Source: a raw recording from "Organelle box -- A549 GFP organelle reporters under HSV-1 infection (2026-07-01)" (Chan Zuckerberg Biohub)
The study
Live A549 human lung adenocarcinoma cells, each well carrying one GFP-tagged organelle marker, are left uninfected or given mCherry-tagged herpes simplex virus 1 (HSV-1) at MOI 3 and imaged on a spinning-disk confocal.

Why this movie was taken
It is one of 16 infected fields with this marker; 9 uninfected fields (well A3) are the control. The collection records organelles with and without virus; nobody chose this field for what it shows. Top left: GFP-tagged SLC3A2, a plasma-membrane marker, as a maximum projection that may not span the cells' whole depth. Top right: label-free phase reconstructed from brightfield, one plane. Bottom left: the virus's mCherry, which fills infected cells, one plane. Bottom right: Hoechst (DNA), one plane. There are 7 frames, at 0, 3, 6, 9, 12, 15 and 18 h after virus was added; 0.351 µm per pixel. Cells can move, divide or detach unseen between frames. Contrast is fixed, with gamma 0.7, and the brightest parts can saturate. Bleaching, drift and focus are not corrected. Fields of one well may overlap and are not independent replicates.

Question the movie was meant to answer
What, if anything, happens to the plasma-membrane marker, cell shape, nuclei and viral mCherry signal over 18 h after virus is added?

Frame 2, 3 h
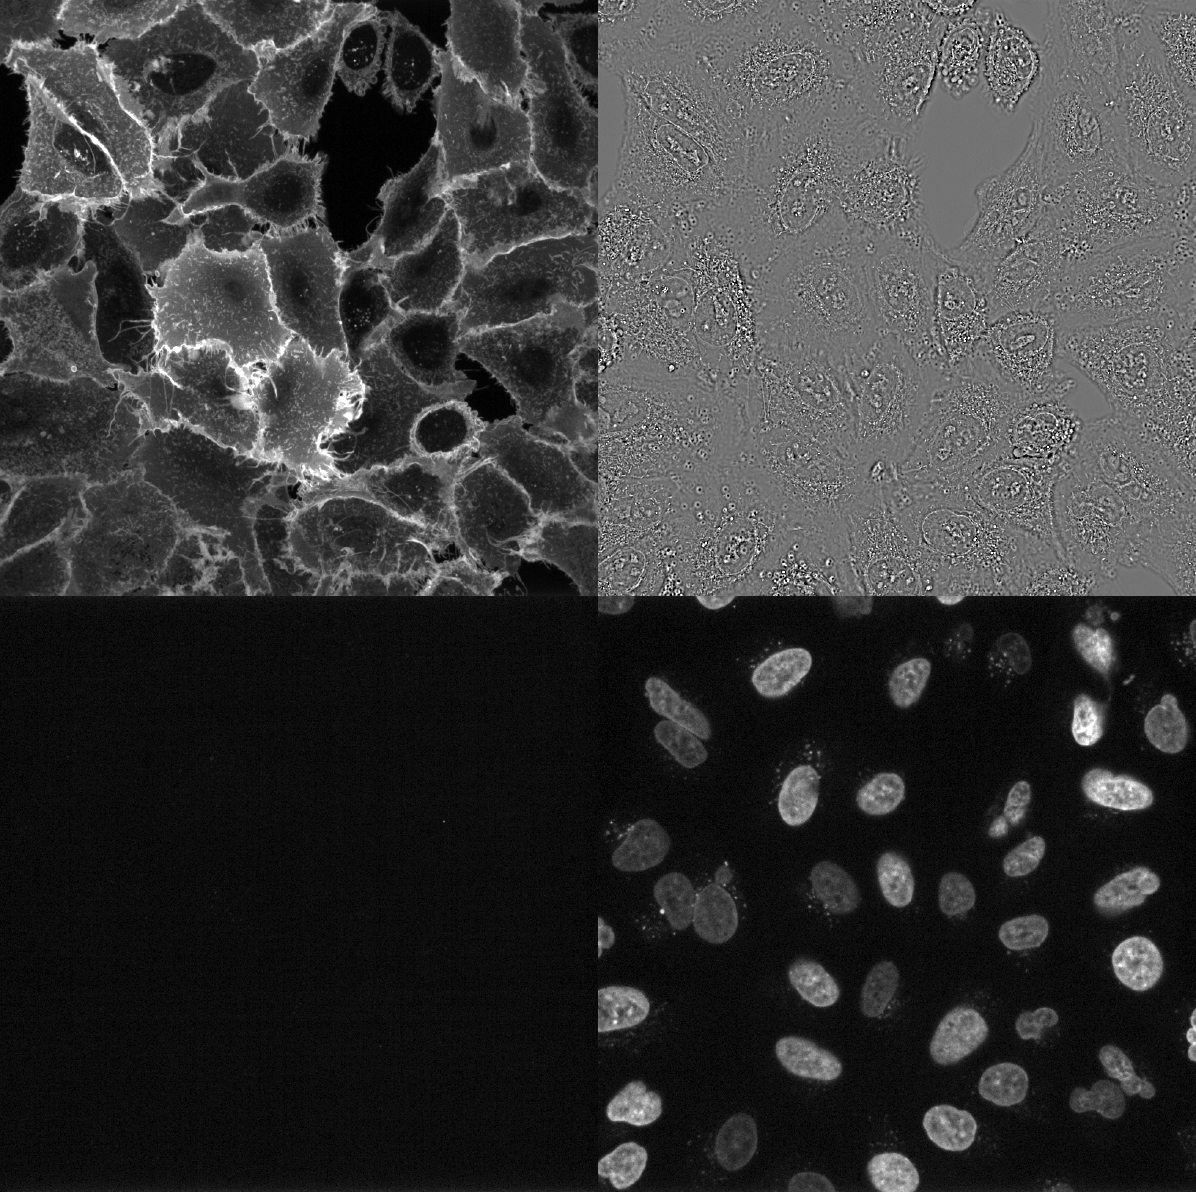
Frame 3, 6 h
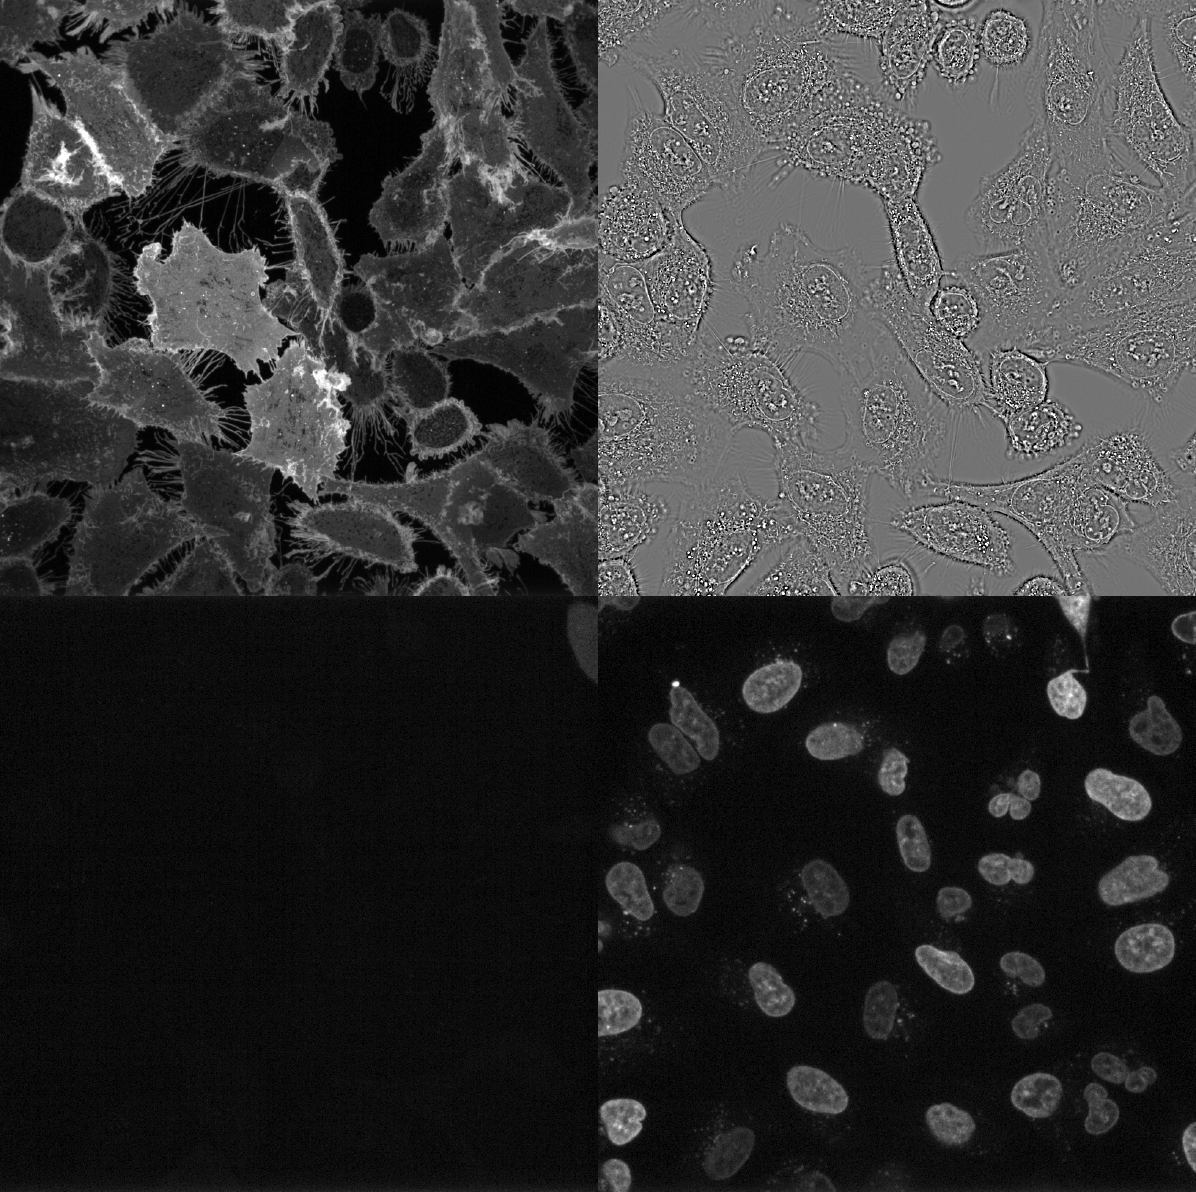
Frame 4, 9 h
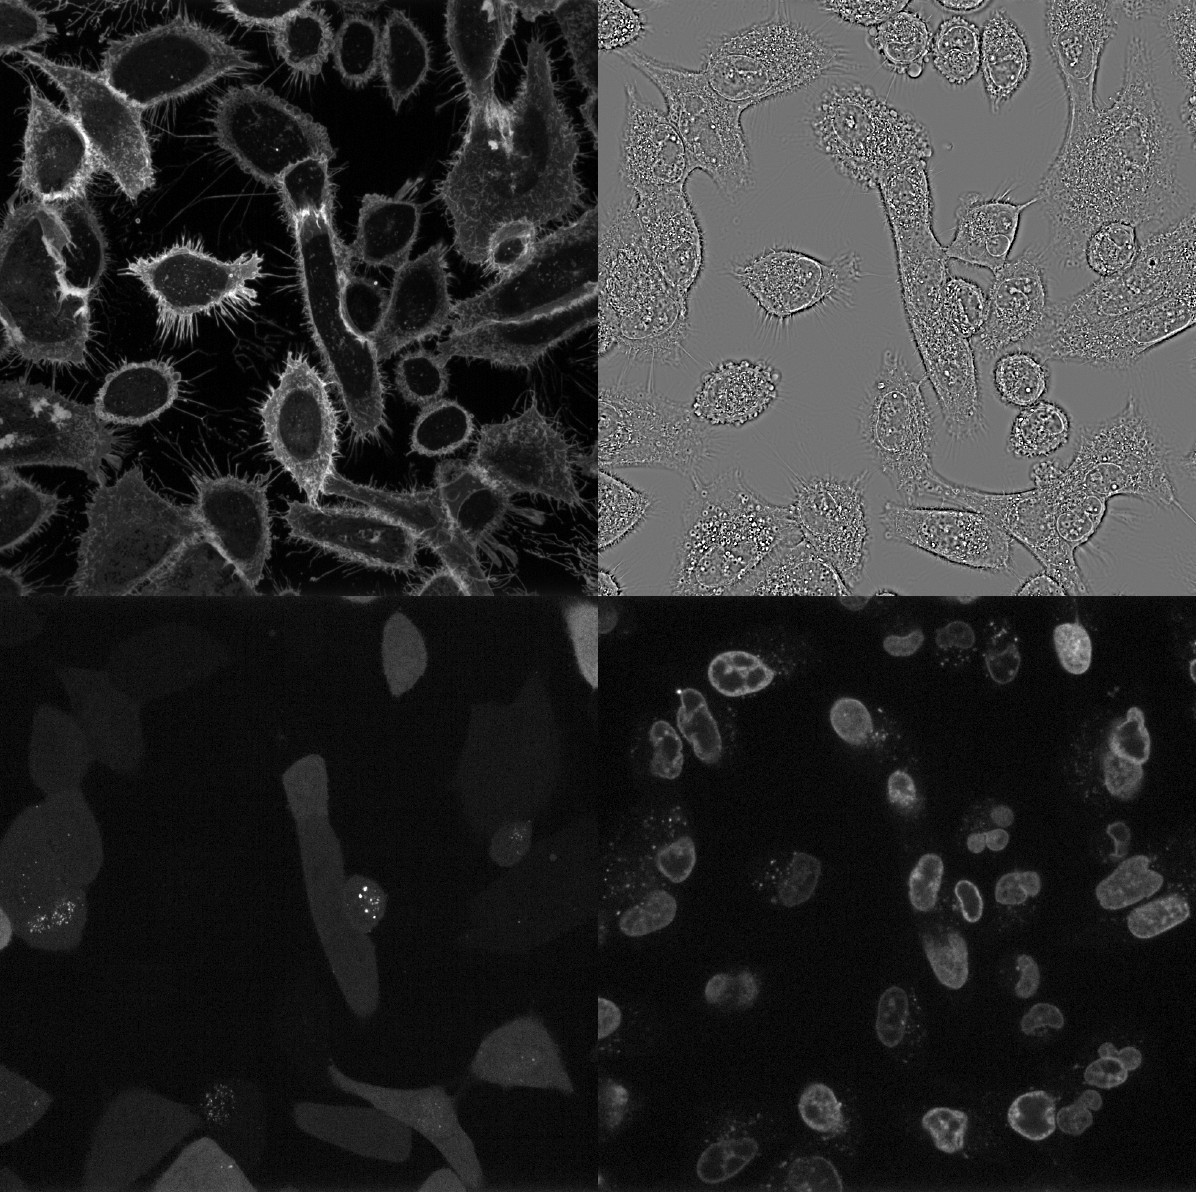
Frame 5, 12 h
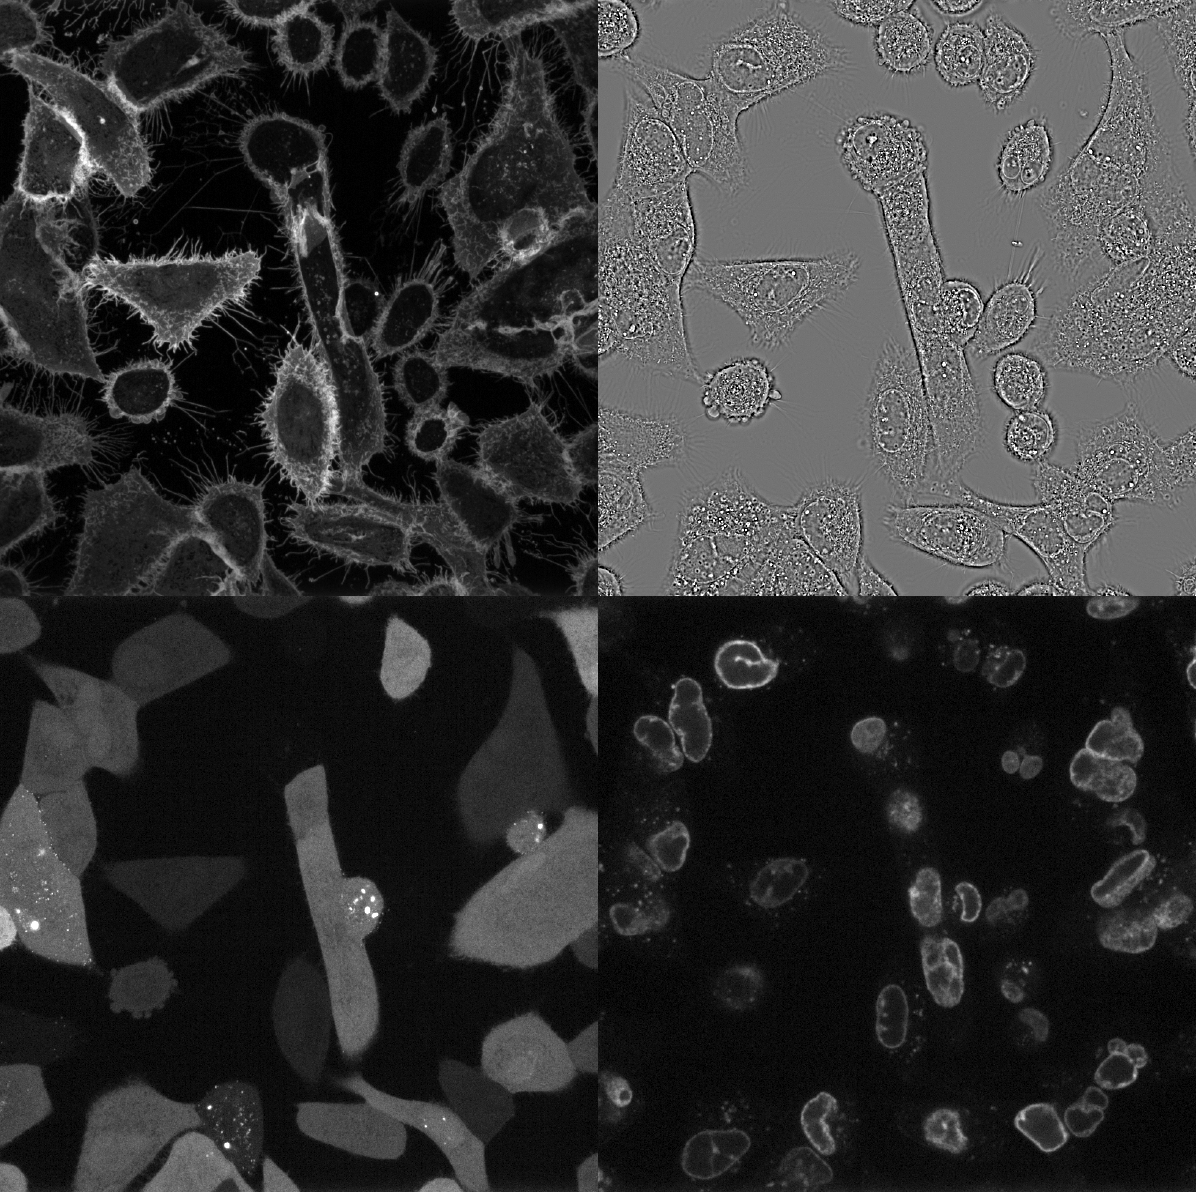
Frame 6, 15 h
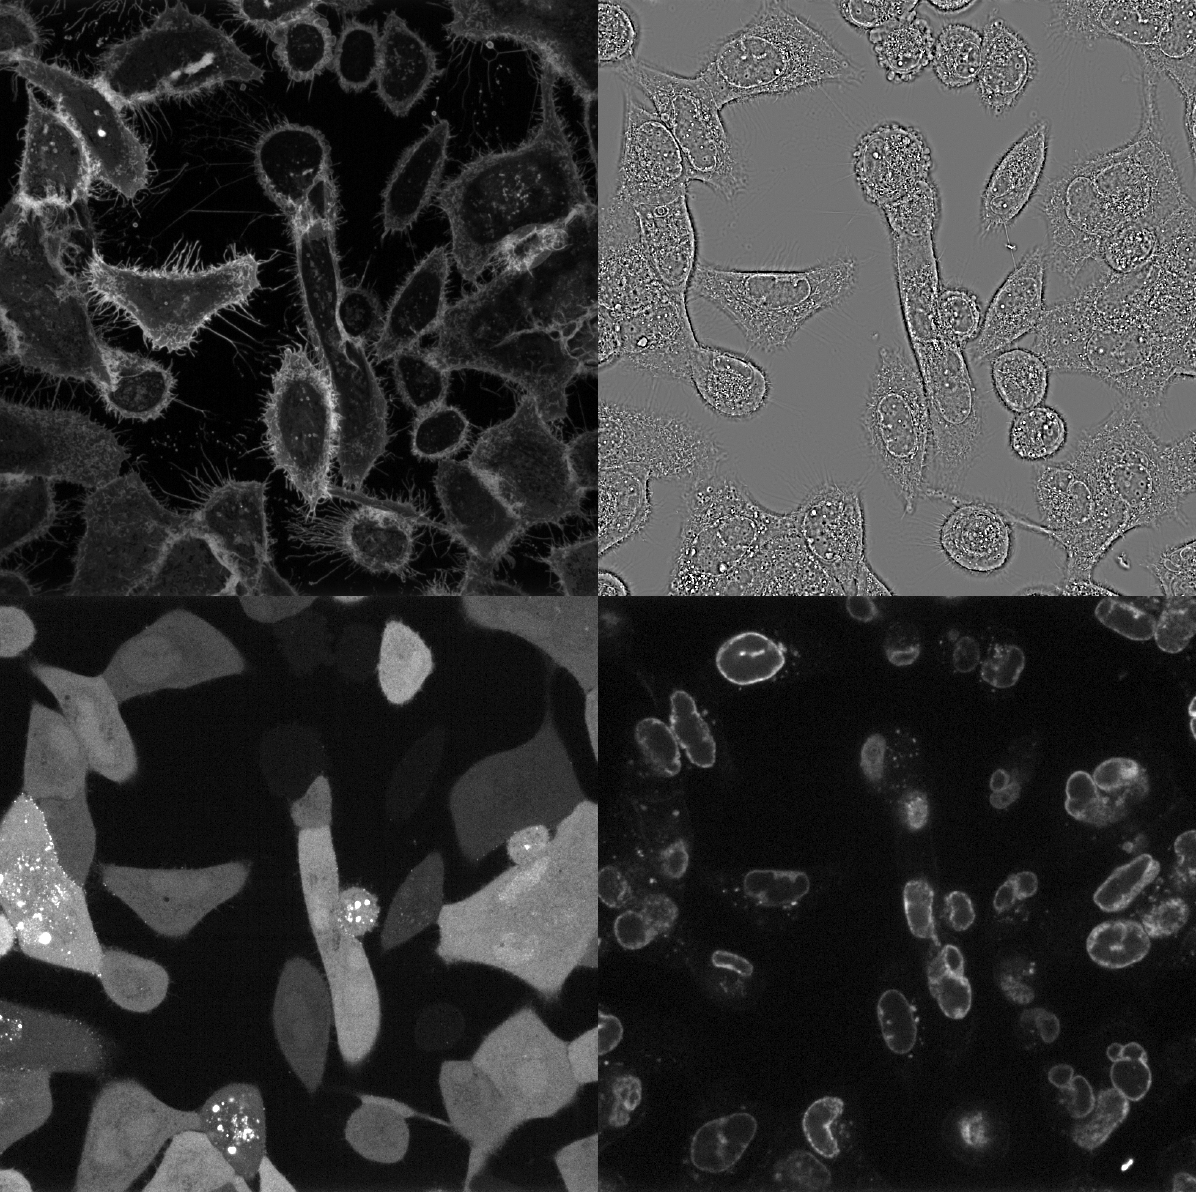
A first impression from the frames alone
Cells retract before detectable viral mCherry, and the retraction can reverse in an infected cell. Seen: gaps open by 6 h, when only one edge cell is clearly mCherry-positive. The central cell shrinks to a spiky body at 9 h without clear mCherry, then re-spreads into a broad triangle by 12 h while its mCherry rises, and it stays spread to 18 h. Known: HSV-1 remodels actin and adhesion, and rounding is usually read as progressive cytopathic effect. Inference: an early, transient contractile state (incoming virion proteins, immediate-early genes or a secreted signal) is followed by partial recovery of adhesion during late expression. The cell may re-spread along the retraction fibres it left behind. Reporter maturation delay could explain the order but not the reversal.

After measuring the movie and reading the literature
Infected cells shrink, and a few partly re-spread
In wells given herpes virus, many lung cancer cells pull in before the virus's red reporter is readable, and three hand-picked cells were measured flattening out again, partly, as their reporter brightened.

What could not be tested comes first. No blind count of re-spreading exists: the automatic outlines missed the central cell's visible growth, and taken at face value show no excess over uninfected cells. None of eight isolated-component tracks in infected fields grew by a quarter. The uninfected control is one well with no documented mock inoculation, and nothing here tests a cause.

Cells in the infected well do pull apart. Covered area in the main field falls from 0.94 at 3 h to 0.86 at 6 h and 0.62 at 9 h, and phase agrees. Three of three other infected fields lose cover; two of two uninfected fields fill in. At 6 h the number of red nuclei in the main field is at the false-positive level, but most of the loss comes between 6 and 9 h, as many cells turn red. Aligned to each cell's own onset, 27 of 36 infected cells were clearly larger two frames before onset than one frame before, against 16-23% at mock onsets in controls. Reporter lag may account for this order.

The reversal is real in the cell named. The bright central cell goes from about 1,700 um2 at 6 h to about 850 at 9 h and about 1,300 at 12 h, a recovery to roughly three quarters. Its nucleus can be followed and is not condensed or divided at 9 h. The GFP panel is a projection that may not span the cell, but single-plane phase shows the same 9 to 12 h growth. Its mCherry at 9 h is borderline rather than absent, then climbs steeply.

Of six hand-picked cells, three were measured reversing: the central cell, a second main-field cell (360 to 573 um2) and one in B_3_3 (480 to 616), each as mCherry rose. The last two rest on GFP outlines. Their minima fall at 12 h, not 9 h. The other three do not add to the count: one contracted while already strongly red, which goes against the order, one was already red when round, and one regained only 14-22%; several of their outlines failed. Field cover does not recover. Ordinary shape change of isolated cells remains a serious rival, and 3 h sampling hides the intermediate steps.

The nearest paper I opened reports vaccinia-infected cells contracting and then respreading as F11 declines. HSV-1 pUL7-pUL51 slows rounding by stabilising adhesions, a possible but untested route. What is left as new is a similar sequence in three HSV-1-infected cells; I found no such HSV-1 report in a limited search.

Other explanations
1. Reporter lag: mCherry must accumulate and mature, so contraction need not be early in infection. For: the central cell is borderline at 9 h, and most of the field loss falls between 6 and 9 h. Against: does not explain the reversal. About 0.7 for the order alone.
2. Ordinary shape change of isolated cells, perhaps along retraction fibres. For: fibres abundant; coverage does not recover; automatic areas grow by over a quarter in 23-24% of infected cells at or one frame after onset, against 16-43% of controls, so no excess, though outlines are unreliable. Against: in 3 measured cells regrowth accompanies mCherry rise, but those were chosen by eye. About 0.6 for the reversal; not excluded.
3. Mitotic rounding. Against: central nucleus single and uncondensed. Under 0.05 there; 3 h gaps could hide events elsewhere.
4. A different cell moved in. Against: nuclear dots, high SLC3A2, position. About 0.05.
5. Projection depth, focus or dimming GFP. Against: phase gives the same 9 to 12 h growth in the central cell, and GFP dims while the outline grows. C and G areas rest on GFP alone. About 0.05 for the central cell, 0.1 for the others.
6. Inoculum, medium or well effect: control is one uninfected well, mock inoculation not documented. About 0.1 for the retraction.
7. Secreted signal: untested; staggered minima in three cells only weakly disfavour a synchronous signal.

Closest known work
Nearest: PMC5425256 (opened at passages): vaccinia WR makes HeLa cells contract and bleb, maximum about 3 h 40 min, after which infected cells begin to respread; respreading correlates with loss of F11. Same: contraction then re-spreading in infected cells. Differs: poxvirus, faster, known viral protein and RhoC-ROCK pathway. Left as new: only the sighting of a similar sequence in three HSV-1-infected A549 cells.
PMC5215335 (opened at passages): HSV-1 pUL7-pUL51 localises to focal adhesions and stabilises them; deletion viruses make cells round up faster. Same: HSV-1 products oppose rounding. Differs: no single-cell reversal in the passages read.
PMC5676043 (opened at passages): live single-cell HSV-1 reporter imaging with motility and morphology features, used to predict onset; no retraction reversal in the passages read.
PMC13431605 (abstract only): HSV-1 US3 drives F-actin remodelling; not area reversal.

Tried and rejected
Nucleus-seeded watershed aligned to mCherry onset: found pre-onset shrinkage but no population re-spreading (medians 0.91, 0.96, 0.87, 0.85 of pre-onset area at 0 to 3 frames after; only onset at 18 h or 15 h could differ, with 4 to 13 cells: 15 h onset 0.94-0.96, 18 h onset, which also drew pre-onset ratios from few cells, 1.09). It also missed the visible growth of the central cell (1031 to 938 um2) and gave G as 607, 334, 114 and C as 413, 230, 377, so its null fails the positive control and is not evidence either way. Isolated-component tracking: 8 infected tracks, none growing by a quarter; no control tracks, and the central cell was missed. Unboxed segmentation merged the central cell with neighbours. Boxes for B, D and E partly failed or were clipped. The claimed start at 3 h (frame 2) is rejected at field level. A blind manual track of all cells was not done.

